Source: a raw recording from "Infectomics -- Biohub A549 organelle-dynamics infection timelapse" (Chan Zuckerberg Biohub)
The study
The archive images live A549 human lung adenocarcinoma cells carrying fluorescent organelle reporters, label-free and by light-sheet fluorescence on the Mantis microscope, uninfected or infected with Zika or dengue virus, to follow organelles during infection.

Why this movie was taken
It is one of 12 dengue fields (MOI 5; wells A2, B4) with the mitochondrial marker; 12 uninfected fields (wells A1, A4) are the control. It was not chosen for its content and may be uneventful. Top: fluorescence projection, green = TOMM20 (mitochondria), magenta = mCherry viral infection sensor. From general knowledge, not the record, such sensors are anchored in the endoplasmic reticulum and enter the nucleus once cut by the viral protease. Bottom: label-free phase of the same field, one plane. 32 frames, 24.9 min apart, from 5 h to 17.88 h after infection (taking the archive's 'hours post perturbation' as the first frame); 0.168 µm per pixel. The projection may not span the whole cell depth; gamma is 0.7, the brightest parts can saturate, and bleaching, drift and focus are uncorrected. Fields of one well may overlap.

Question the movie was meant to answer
Do the mitochondria, the sensor signal and its location, and cell shape change over these hours of dengue exposure, and if so when and in which cells?

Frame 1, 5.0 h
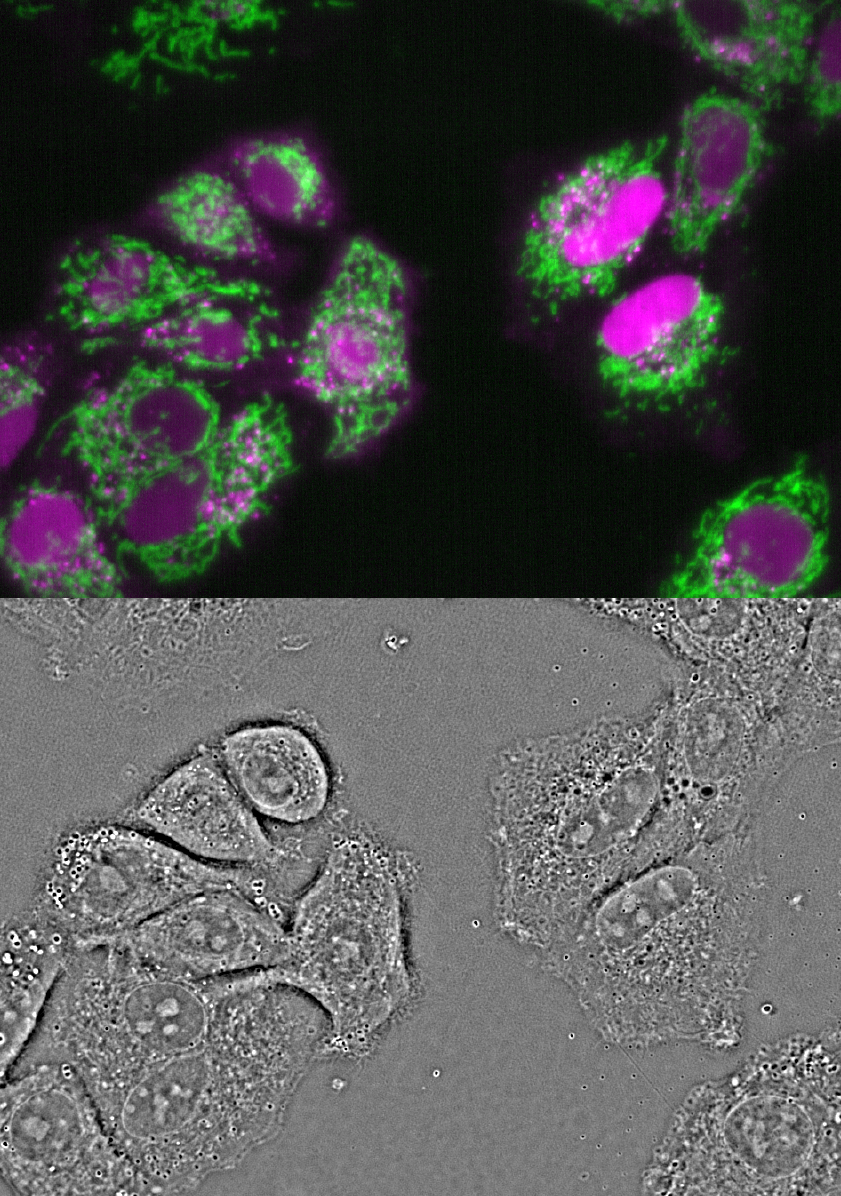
These are A549 lung epithelial cells, flattened in loose clusters. Their mitochondria carry TOMM20, an outer-membrane import receptor, and normally keep fusing, dividing and moving along microtubules. Dengue virus enters by endocytosis and translates its RNA at the endoplasmic reticulum into a polyprotein that the viral protease NS2B-NS3 helps to cut. If the sensor works as such sensors usually do, the same protease frees mCherry to enter the nucleus. In A549 cells this protease also cleaves mitofusins and impairs mitochondrial fusion [PMC4696832], so the movie tests whether reporter and organelle change together.

At 5 h the cells look healthy: most mitochondria form threads and short tubules around the nucleus, and phase shows intact nuclei with clear nucleoli and spread margins. The rounder, thicker cells of the left cluster have more crowded mitochondria, probably because of their shape.

The sensor is already nuclear in most cells, weakly in many, and two neighbouring cells on the right have far brighter nuclei. In contrast, the two cells at the top of the left cluster and the cell on its inner flank still hold a diffuse cytoplasmic haze of mCherry, as uncut sensor would. Uninfected sensor cells in another well keep their nuclei no brighter than the surrounding cytoplasm, so nuclear mCherry here could mean cleavage; but in other work a similar reporter moved only from about 8 h [PMC9640912], so a difference between cell lines or in expression is not excluded. The cytoplasmic puncta are probably lysosomes, where mCherry resists degradation; uninfected cells have them too. A rise within a cell would be the stronger sign of infection.

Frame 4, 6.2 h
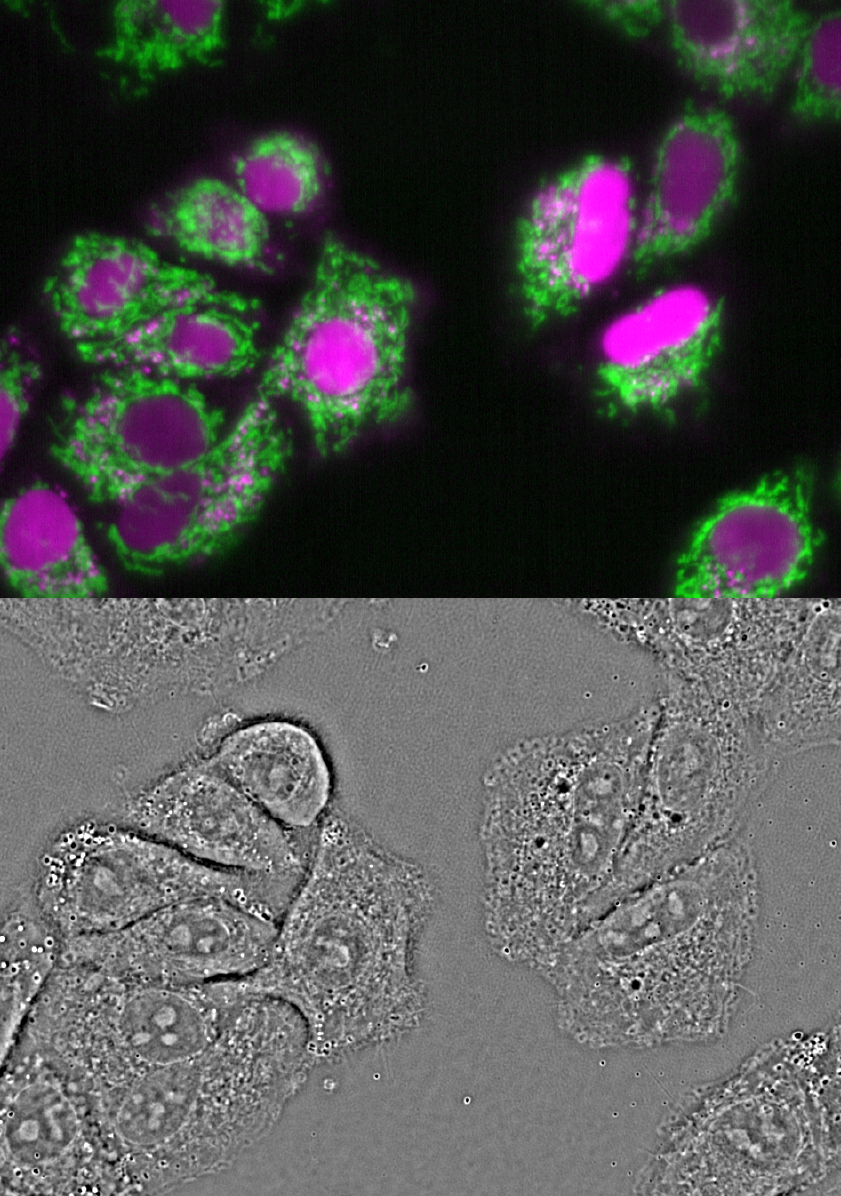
Nuclear mCherry is rising in two cells of the left cluster. In the cell on the inner flank, the nucleus was weak at 5 h, with signal around it; it then brightened in every frame to about one and a half times its starting level. The topmost cell gains a similar fraction, while its diffuse cytoplasmic haze begins to thin. The dim pair below hardly changes and the bottom-right nucleus gains only about a tenth, so exposure or focus cannot account for most of it. Movement of mCherry from cytoplasm to nucleus is what cleavage by early NS2B-NS3 should produce, and neither cell showed mitotic rounding that could have let uncut sensor in. However, the inner-flank cell also spread and flattened, which may have brought more of its nucleus into the projection, so infection remains probable rather than shown.

Mitochondria in both cells are still threads and tubules, and nucleoli are intact: if protease is active, it has not yet visibly remodelled the network. The two brightest nuclei on the right are largely saturated, so further entry there cannot be judged.

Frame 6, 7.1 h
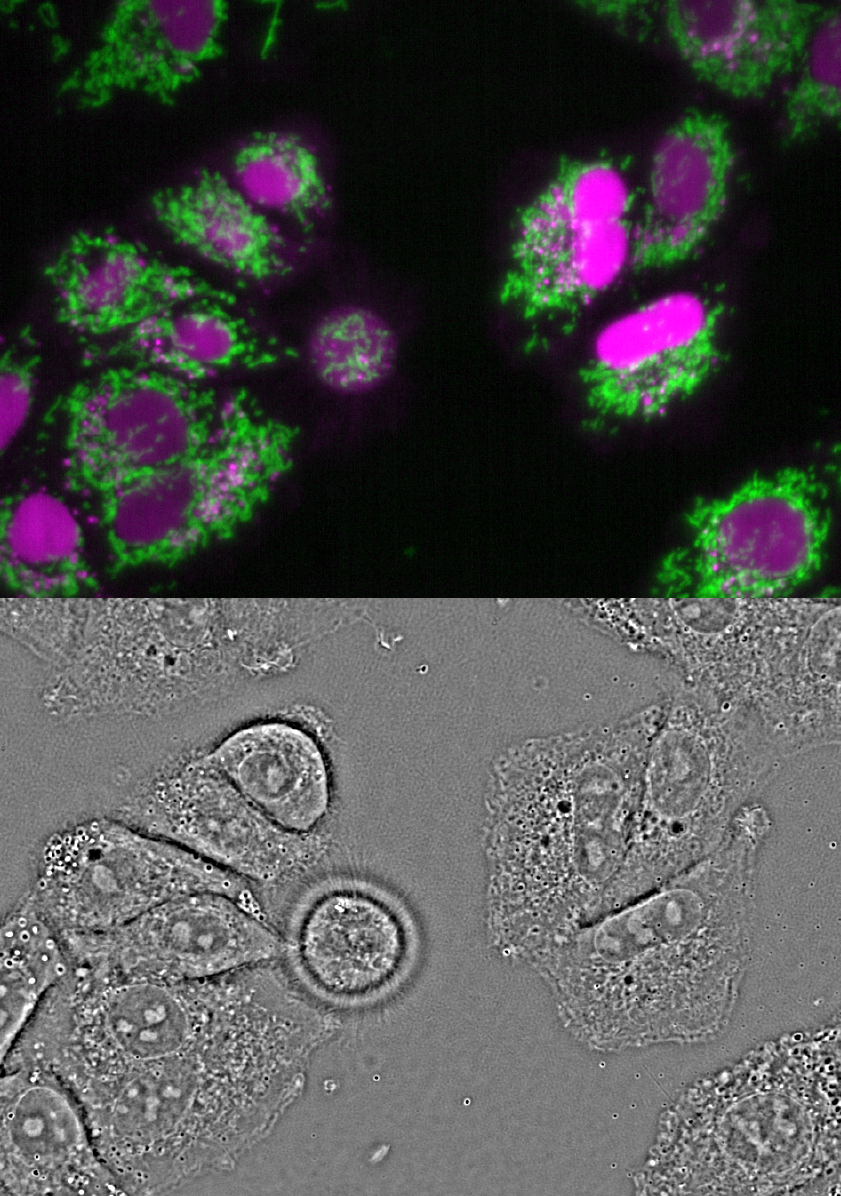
The cell on the inner flank of the left cluster is entering mitosis. At 6.7 h it was still spread, but its nucleoli and nuclear outline had faded in phase while mCherry remained nuclear, which fits prophase. By 7.1 h it had rounded into a smooth sphere fringed by fine retraction fibres, and mCherry had spread through the cell, as expected once the nuclear envelope breaks down. Chromosomes are not labelled, so the exact stage is unknown. Without blebbing or fragmentation, and with TOMM20 still marking short curved threads, early death is less likely. The signal looks fainter partly from dilution, and perhaps because the projection misses some of the taller cell.

This makes my earlier reading of this cell less certain: its nuclear rise came just before division and may partly reflect G2 growth or import. Division cannot explain the topmost cell, whose nucleus keeps gaining mCherry as its cytoplasmic haze fades, while it stays in interphase. Its lower neighbour and the lower-left nucleus are also brighter than at 5 h. Mitochondria in all of them remain threads and tubules.

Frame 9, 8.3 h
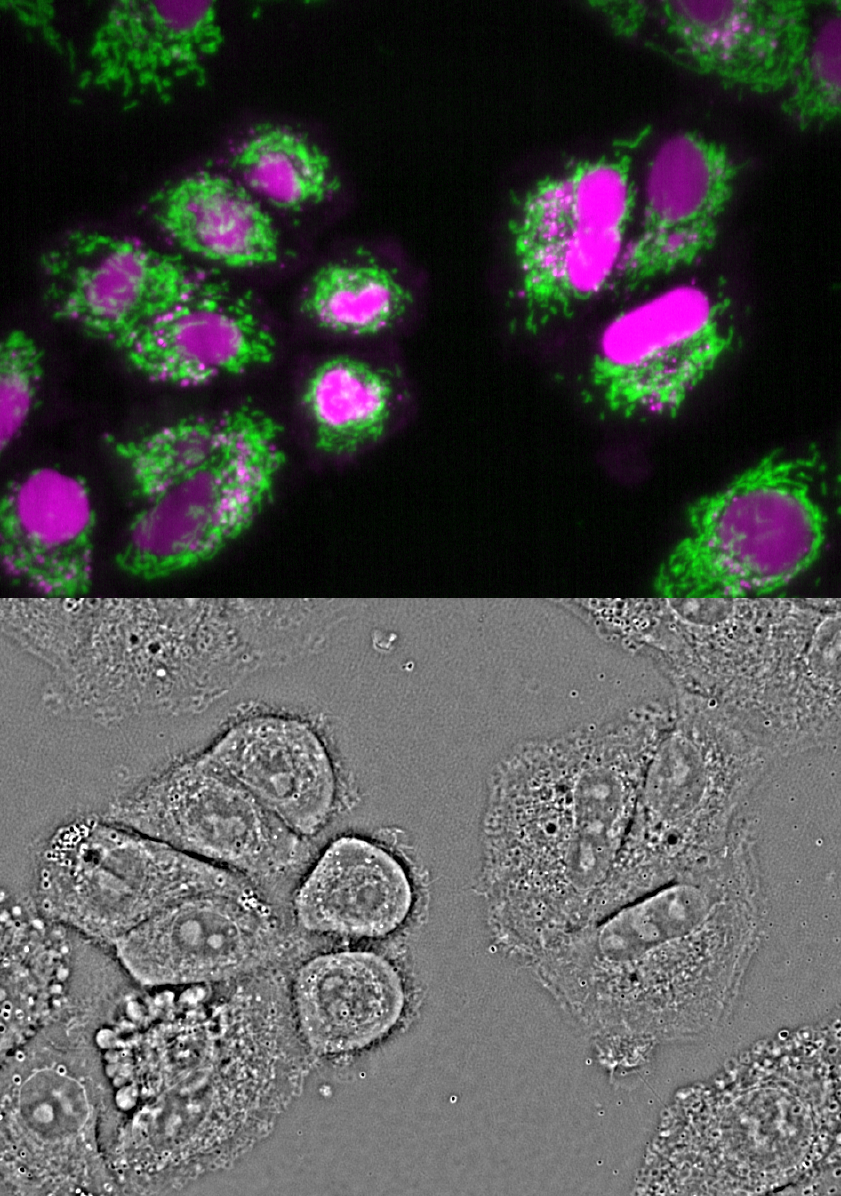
The rounded cell has completed division, confirming mitosis. By 7.5 h it was two daughters, each with TOMM20-marked threads, so the mitochondria were shared out. mCherry was then still mostly spread through the cytoplasm. By 7.9 h it had gathered in compact, lobed nuclei, and by 8.3 h it was brighter there as nuclear outlines returned in phase. Reformed envelopes have probably resumed import. Reaccumulation this fast suggests mobile, import-competent mCherry, but it cannot tell new cleavage from sensor already cut in the mother, and small, thick daughters also look brighter.

The two cells at the top of the left cluster continue a slower transfer without dividing: their nuclear mCherry is now about twice its 5 h level, and most of the diffuse cytoplasmic signal has gone. Loss on one side with gain on the other fits sensor cleavage better than a change in brightness alone.

In the dim pair beside the daughters, the upper cell abruptly contracted between 7.9 and 8.3 h, covering itself in large blebs as its nuclear mCherry largely disappeared. Apoptosis with a leaking nucleus is probable, though a blebbing mitotic entry remains possible. It showed no prior sensor rise or clear mitochondrial fragmentation, so nothing here ties this to dengue. The left-edge cell also fringes itself with small blebs from 7.5 h, but keeps its mitochondria and nuclear mCherry.

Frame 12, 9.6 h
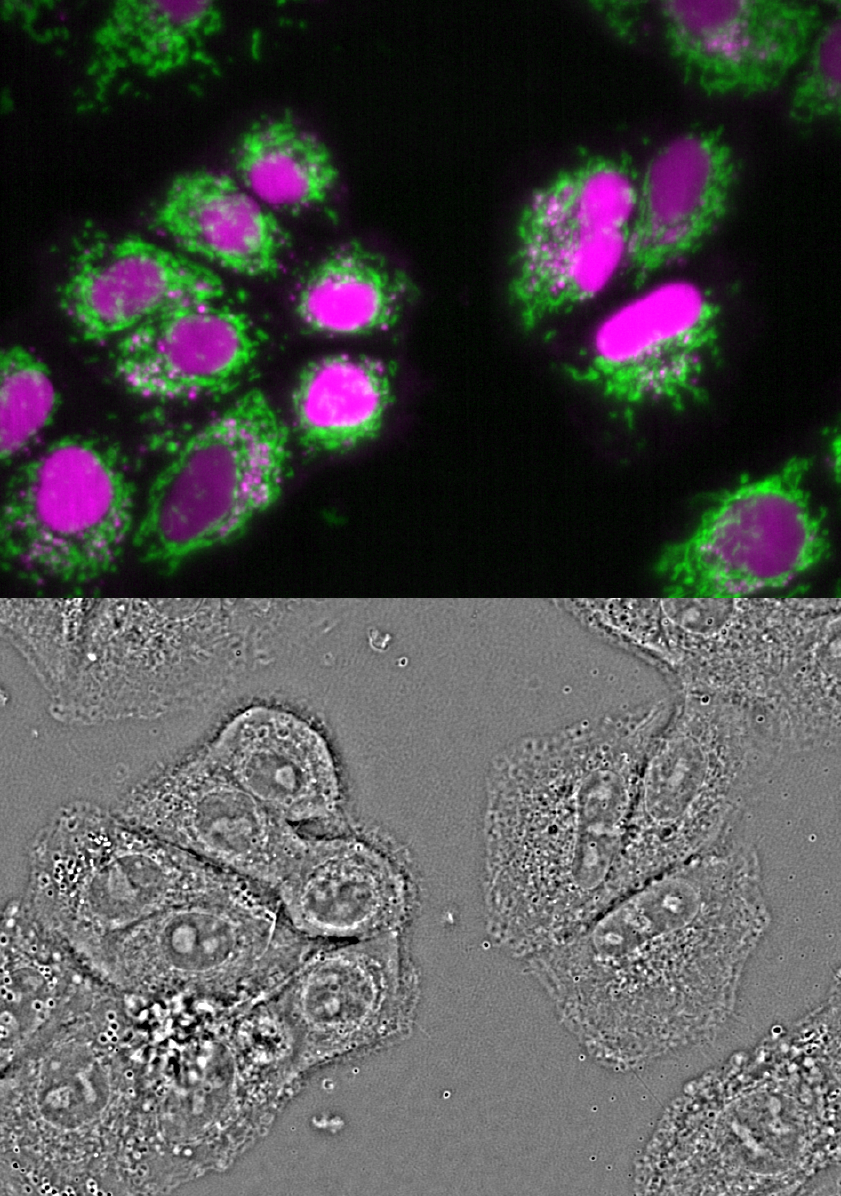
The blebbing cell has finished dying, which rules out mitotic entry and makes apoptosis the best reading. By 8.7 h it had contracted into a ball of blebs. By 9.2 h it was collapsing into granular fragments, and its TOMM20 network had dwindled from a short-thread mesh to scattered puncta, most of them gone by 9.6 h. Its neighbour keeps an intact nucleus, still dim in mCherry, and long mitochondrial threads, so the death did not spread. Its cause remains unknown. The left-edge cell loses most of its marginal blebs and respreads with clear nucleoli, so its blebbing was a passing contraction.

The two daughters are re-entering interphase: they flatten and rejoin the cluster as rounder nuclei with visible nucleoli form. Their nuclear mCherry keeps rising, the lower one mottled until 9.2 h and nearly uniform by 9.6 h, as expected from continued import and nuclear growth; new cleavage cannot be separated from this.

Sensor transfer continues without division: the two topmost nuclei and the lower-left nucleus now hold roughly twice their 5 h mCherry, and the left-edge nucleus is also brighter. The dim nucleus has not changed and the bottom-right one gained only about a fifth, so focus or exposure is not the main cause. Sustained cleavage is the likeliest reading, though flattening may add to it. Their mitochondria are not clearly remodelled.

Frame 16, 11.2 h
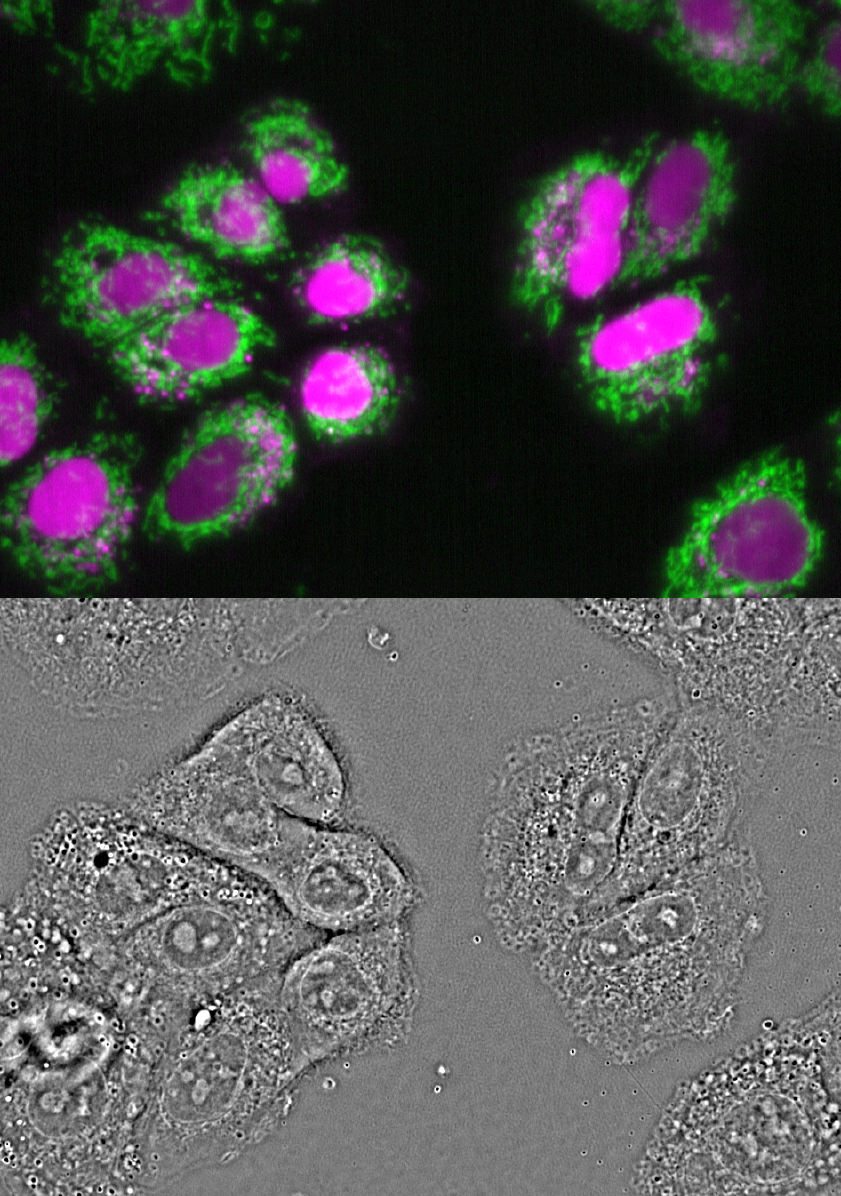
The rise in nuclear mCherry slows toward a plateau in the dengue-exposed cells, while mitochondria remain threads and short tubules. The topmost and lower-left nuclei gain little after 9.6 h, holding about twice their 5 h level, and the pair in the middle of the cluster rises modestly. In the top two cells the diffuse cytoplasmic pool is nearly spent, leaving mainly puncta, so further transfer may now be limited by how fast new sensor is made. The bottom-right and dim nuclei stay level, as they have throughout. The two daughters continue to spread as interphase cells with clear nucleoli, but their sensor is too near saturation to judge further import.

The apoptotic cell's remains, with no clear TOMM20 network left, loosen and appear to drift across the cluster by 10.4 h. The dim neighbour beneath keeps its nucleus and long threads.

In the upper-left cell, a phase-dark body that had been visible beside the nucleus since about 7 h becomes rounder and clearer from 10.0 h, and by 11.2 h mitochondria clearly skirt it. It is probably a fluid-filled vacuole, perhaps an enlarged endosome or macropinosome. Similar dark bodies occur in uninfected cells, so a single one is weak evidence of infection.

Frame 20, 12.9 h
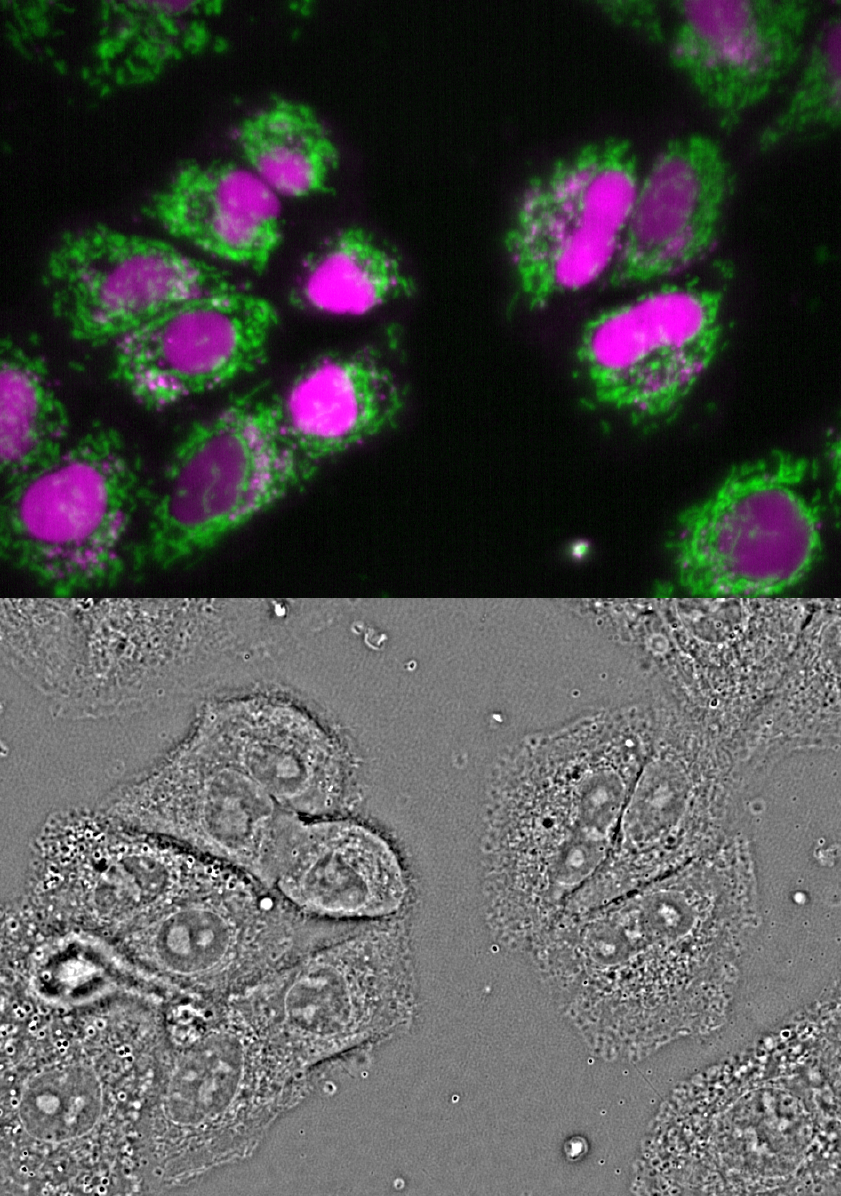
The cells remain viable, and nuclear mCherry holds near the level it reached by 11 h. The two nuclei at the top of the left cluster dip and recover together at 12.1 and 12.9 h; nearly all nuclei dip in those frames, including steady ones, so this is focus or exposure rather than loss of sensor, and mitochondria crossing the nuclei add to it. TOMM20 still marks threads and tubules, with no lasting fragmentation, so the sensor change has not been matched by visible mitochondrial remodelling. The lower daughter has spread broadly and sends mitochondria outward, while its sister stays more compact.

The vacuole in the upper-left cell persists: its phase-dark body is still present at 12.9 h, although the gap in the mitochondria is less distinct. Progressive vacuolation is not supported.

Phase indicates that the two brightest cells on the right each hold two nuclei or one deeply bilobed nucleus. Higher ploidy could raise sensor expression without infection.

The apoptotic remains have stretched into a string across the cluster. A particle carrying both reporters settles on bare substrate by 12.5 h and is probably a dead-cell fragment of unknown origin.

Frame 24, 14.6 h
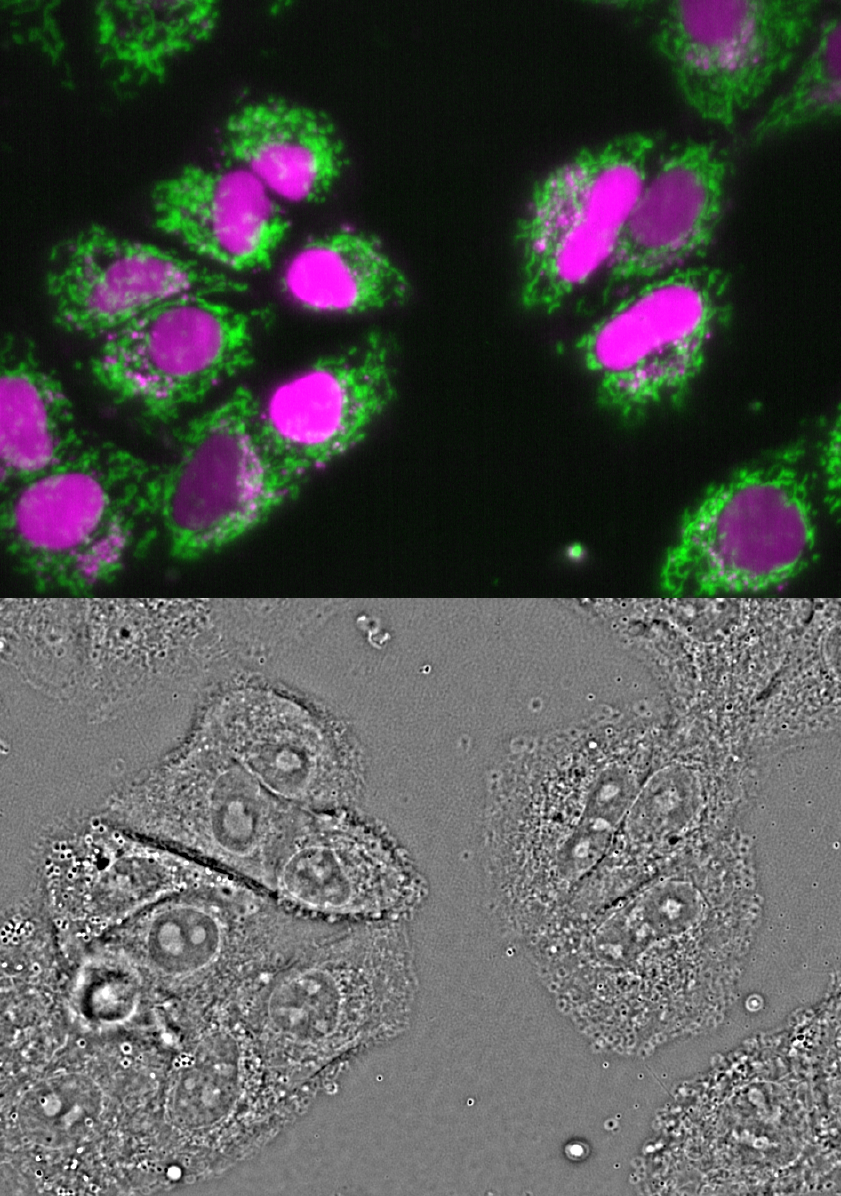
The dengue-exposed cells remain viable, and the clearest change is continued recovery from division. The compact upper daughter, still thick and smoothly rounded at 12.9 h, flattens into a tapered interphase cell with a ruffled leading edge and clear nucleoli. Mitochondria extend into its taper, probably following microtubules and supplying the spreading side. Its lower sister also keeps long threads reaching outward.

The top two nuclei of the left cluster creep upward in mCherry, above their level around 11 h and to well over twice that at 5 h, while the bottom-right nucleus stays flat. Slow continuing cleavage or new synthesis of sensor fits this. The left-edge nucleus looks fuller and more even by 14.1–14.6 h, but it is also shifting further into view, and mitochondria overlying it clear away. The dim neighbour stays dim, with mCherry clustered beside its nucleus. Mitochondria remain threads and tubules throughout.

In the upper-left cell, a mitochondria-free gap beside the nucleus is clear again from 13.3 h, at the dark body that phase still shows, so the vacuole persists.

The apoptotic string recoils into a compact ball, with no visible engulfment.

